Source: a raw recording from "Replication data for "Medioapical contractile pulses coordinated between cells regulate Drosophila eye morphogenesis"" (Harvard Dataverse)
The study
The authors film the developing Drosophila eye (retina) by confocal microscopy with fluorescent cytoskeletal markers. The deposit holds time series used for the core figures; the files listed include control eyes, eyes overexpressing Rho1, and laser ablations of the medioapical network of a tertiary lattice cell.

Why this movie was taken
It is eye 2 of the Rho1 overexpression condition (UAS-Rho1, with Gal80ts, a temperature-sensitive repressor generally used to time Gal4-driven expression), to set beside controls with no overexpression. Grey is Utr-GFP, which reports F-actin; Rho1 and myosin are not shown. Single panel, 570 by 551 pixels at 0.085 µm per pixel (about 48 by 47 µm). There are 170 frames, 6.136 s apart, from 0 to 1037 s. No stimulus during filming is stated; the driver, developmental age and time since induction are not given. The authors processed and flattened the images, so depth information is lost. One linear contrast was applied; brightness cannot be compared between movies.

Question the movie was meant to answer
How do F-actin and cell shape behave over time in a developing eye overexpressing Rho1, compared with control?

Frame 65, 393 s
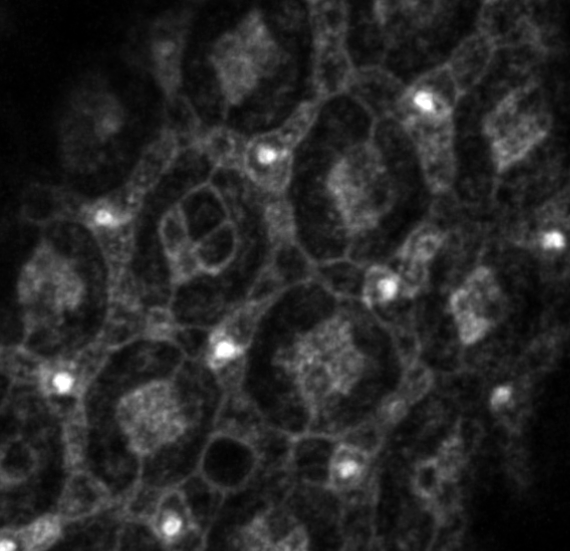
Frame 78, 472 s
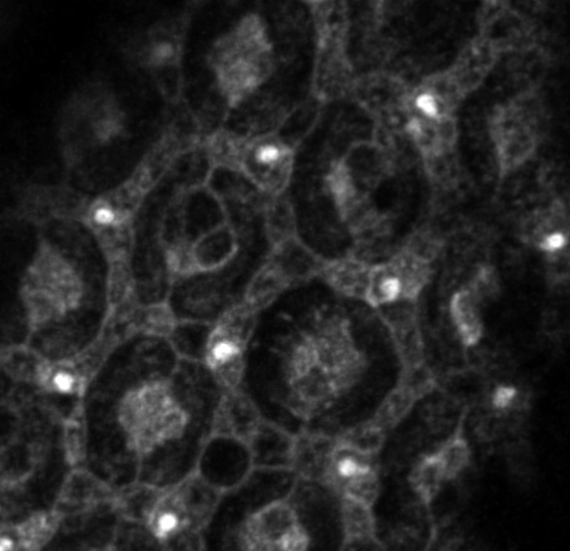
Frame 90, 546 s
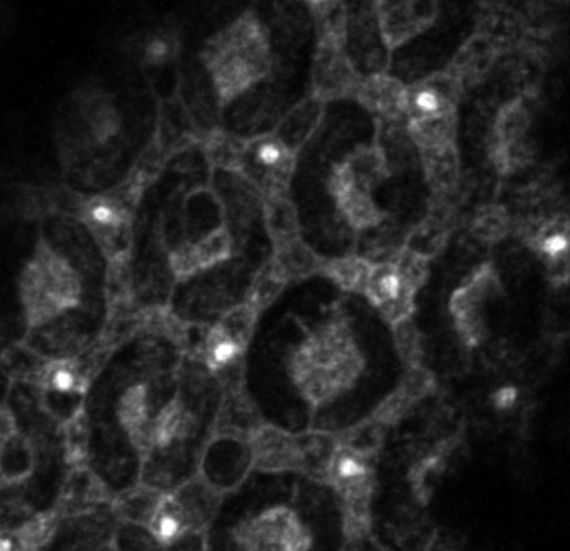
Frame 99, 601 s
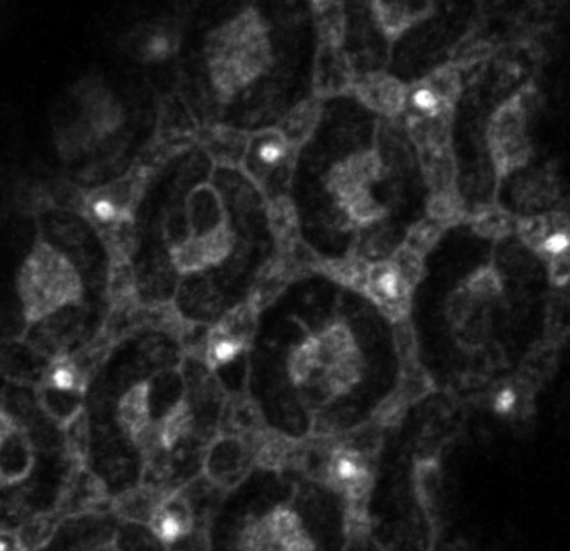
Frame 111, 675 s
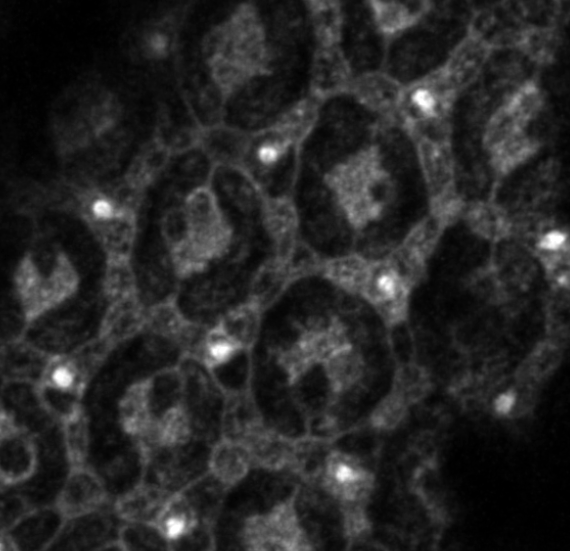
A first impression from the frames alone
Short F-actin spikes appear in a primary pigment cell just outside the cone core while the rest of that apex empties. Seen: around 442 s the central cone mesh becomes loose and speckled. By about 472-503 s short bright streaks stand in the normally featureless primary cell apex, next to the core and roughly radial to it. They are visible in the sampled frames at 503, 528, 546, 558, 589 and 601 s, fading around 620-650 s. The surrounding primary apex is unusually dark at the same time. The notes do not describe them and no other ommatidium shows them as clearly. Inference: they could be actin bundles or retraction fibres left at the cone-primary border as the cone core compacts, membrane folds seen edge-on, or formin-built bundles, since Rho1 is known to activate Diaphanous. Their persistence for about two minutes in roughly one place argues against noise.

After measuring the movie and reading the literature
One actin-marked strand in a fly eye cell
In 1 of 11 eye units scanned in two fly eyes making extra Rho1, a single hooked strand of actin signal about 2-4 micrometres long stood for roughly two minutes in a support cell; whether it is an actin cable, a membrane fold or a cell border cannot be told from this movie.

What this needs and lacks: a z-stack to exclude a fold or another depth, a junction or membrane marker to exclude a cone-cell border, and myosin or formin perturbation for cause. None exists in these flattened single-channel movies. The strand's nature is therefore undecided.

Primary pigment cells form a dark collar round four actin-rich cone cells. In the central ommatidium the first reader saw bright streaks in that collar. They are real but simpler: one hooked strand with brief faint rays and dots. It is the only clear event in 11 scanned Rho1 ommatidia (1 of 5 here, 0 of 6 in eye3).

At 430-448 s the cone mesh spreads and dims and a distal spot or arc appears. From 503 to 607 s it is joined to the core. It is about 4 µm long, then shortens to 2.3 µm as the core shrinks to about 26 µm². Contrast is 13-26 at frames 83-104, against 2.6-4.0 before frame 70 and at most 5.7 in two other sectors until frame 107; one of these later rises to 18.7 for unknown reasons. The strand's absolute signal about doubles while its background falls, so darkening alone did not reveal it.

Could processing have made it? Drift, repeated frames and jumps are excluded. Averaging is not the cause: it is visible in single frames. Flattening could have brought in a fold or another depth; a slight local sharpening at onset leaves that open.

Where is it? Its outer two points are never inside the bright core at four thresholds, but its inner half sometimes is, and such a map cannot see a darkened cone cell. I put a primary-cell actin strand at about 40%, fold or depth 30%, cone-cell outline 25%.

Evidence against a general rule: collars dimmed in 6 of 11 Rho1 ommatidia, some near field edges, and only 1 of these 6 shows a clear strand. Similar-looking arms in eye3 lie mostly where the core later spreads and are probably cone borders. No convincing strand was seen in 10 control ommatidia, but that collar is grainier and the scan missed the eye3 arms. No link to Rho1 can be claimed. The ablation movies were uninformative.

The source article was unreadable. PMC12848579, the nearest paper opened, already shows actin filaments, unexplained whiskers and formin-dependent ribs in wild-type primary cells. What remains is a single brief strand beside a changing core: a lead of modest interest.

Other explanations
1. Apical membrane fold, or structure at another depth brought in by the flattening (about 30%). For: broad, curved, bounds a very dark pocket; slight sharpening at onset. Against: no abrupt jump. Test needed: z-stack; not available.
2. Outline of a ballooning cone cell, or an exposed cone border (about 25%). For: cone cells often open as dark holes with thin bright outlines; the eye3 arms lie largely where the core later spreads (45, 136 and 168 of 170 frames at three points; 8 at the tip). Against: no closed outline; outer points never in bright core, though that map cannot exclude a dark cone cell. Test needed: junction marker; not available.
3. Retraction fibre left by the shrinking core (about 4%). Against: the distal part appears first, while the core is widening.
4. Noise, drift or repeated frames (about 1%), rejected by persistence, contrast and drift checks.

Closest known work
Nearest opened: PMC12848579, Development 2026. Live Lifeact-GFP shows F-actin filaments emerging in primary pigment cells, a subset parallel and perpendicular to the primary:lattice border, 'whisker-like' tufts of unclear nature, then ribs spanning outer to inner junctions, with myosin, needing Diaphanous and DAAM. Same: F-actin strands in the apex of the same cell type. Differs: wild type, many filaments, hours of development. Left as possibly new: only the solitary, minutes-long strand beside a changing core.
PMC8180261 (opened): states that primary cells have contractile medial actomyosin (citing Blackie 2020) and cone cells pulsatile medial myosin. Same: networks that could make such a strand. Differs: no strand in the passages read.
PMC10737437 (source) and PMC5856465: tried, not readable.
PMC5443664: search opening only, cone-cell shape and contractility; not opened.

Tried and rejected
- Automated segment scan, 5 main, 6 eye3, 10 control ommatidia: recovered the known strand (main ommatidium 0, frames 74, 95), but other top hits were, by eye, cell borders, holes, edges or texture. It missed the eye3 arms (relative scores 0.03-0.14), so it gives no rate.
- Targeted measurement found those arms: left 9-13.2, right 9.3-20.3, lower-left 8.9-23.2 at frames 2-8, against 0.2-4.4 in null sectors.
- 'Merely unveiled by thinning' rejected: absolute signal rose.
- 'Whole inner half outside the core' dropped: threshold-dependent.
- 'Emptying predicts strands' not supported: 1 of 6.
- Growth outward from the core rejected. First ridge script failed.

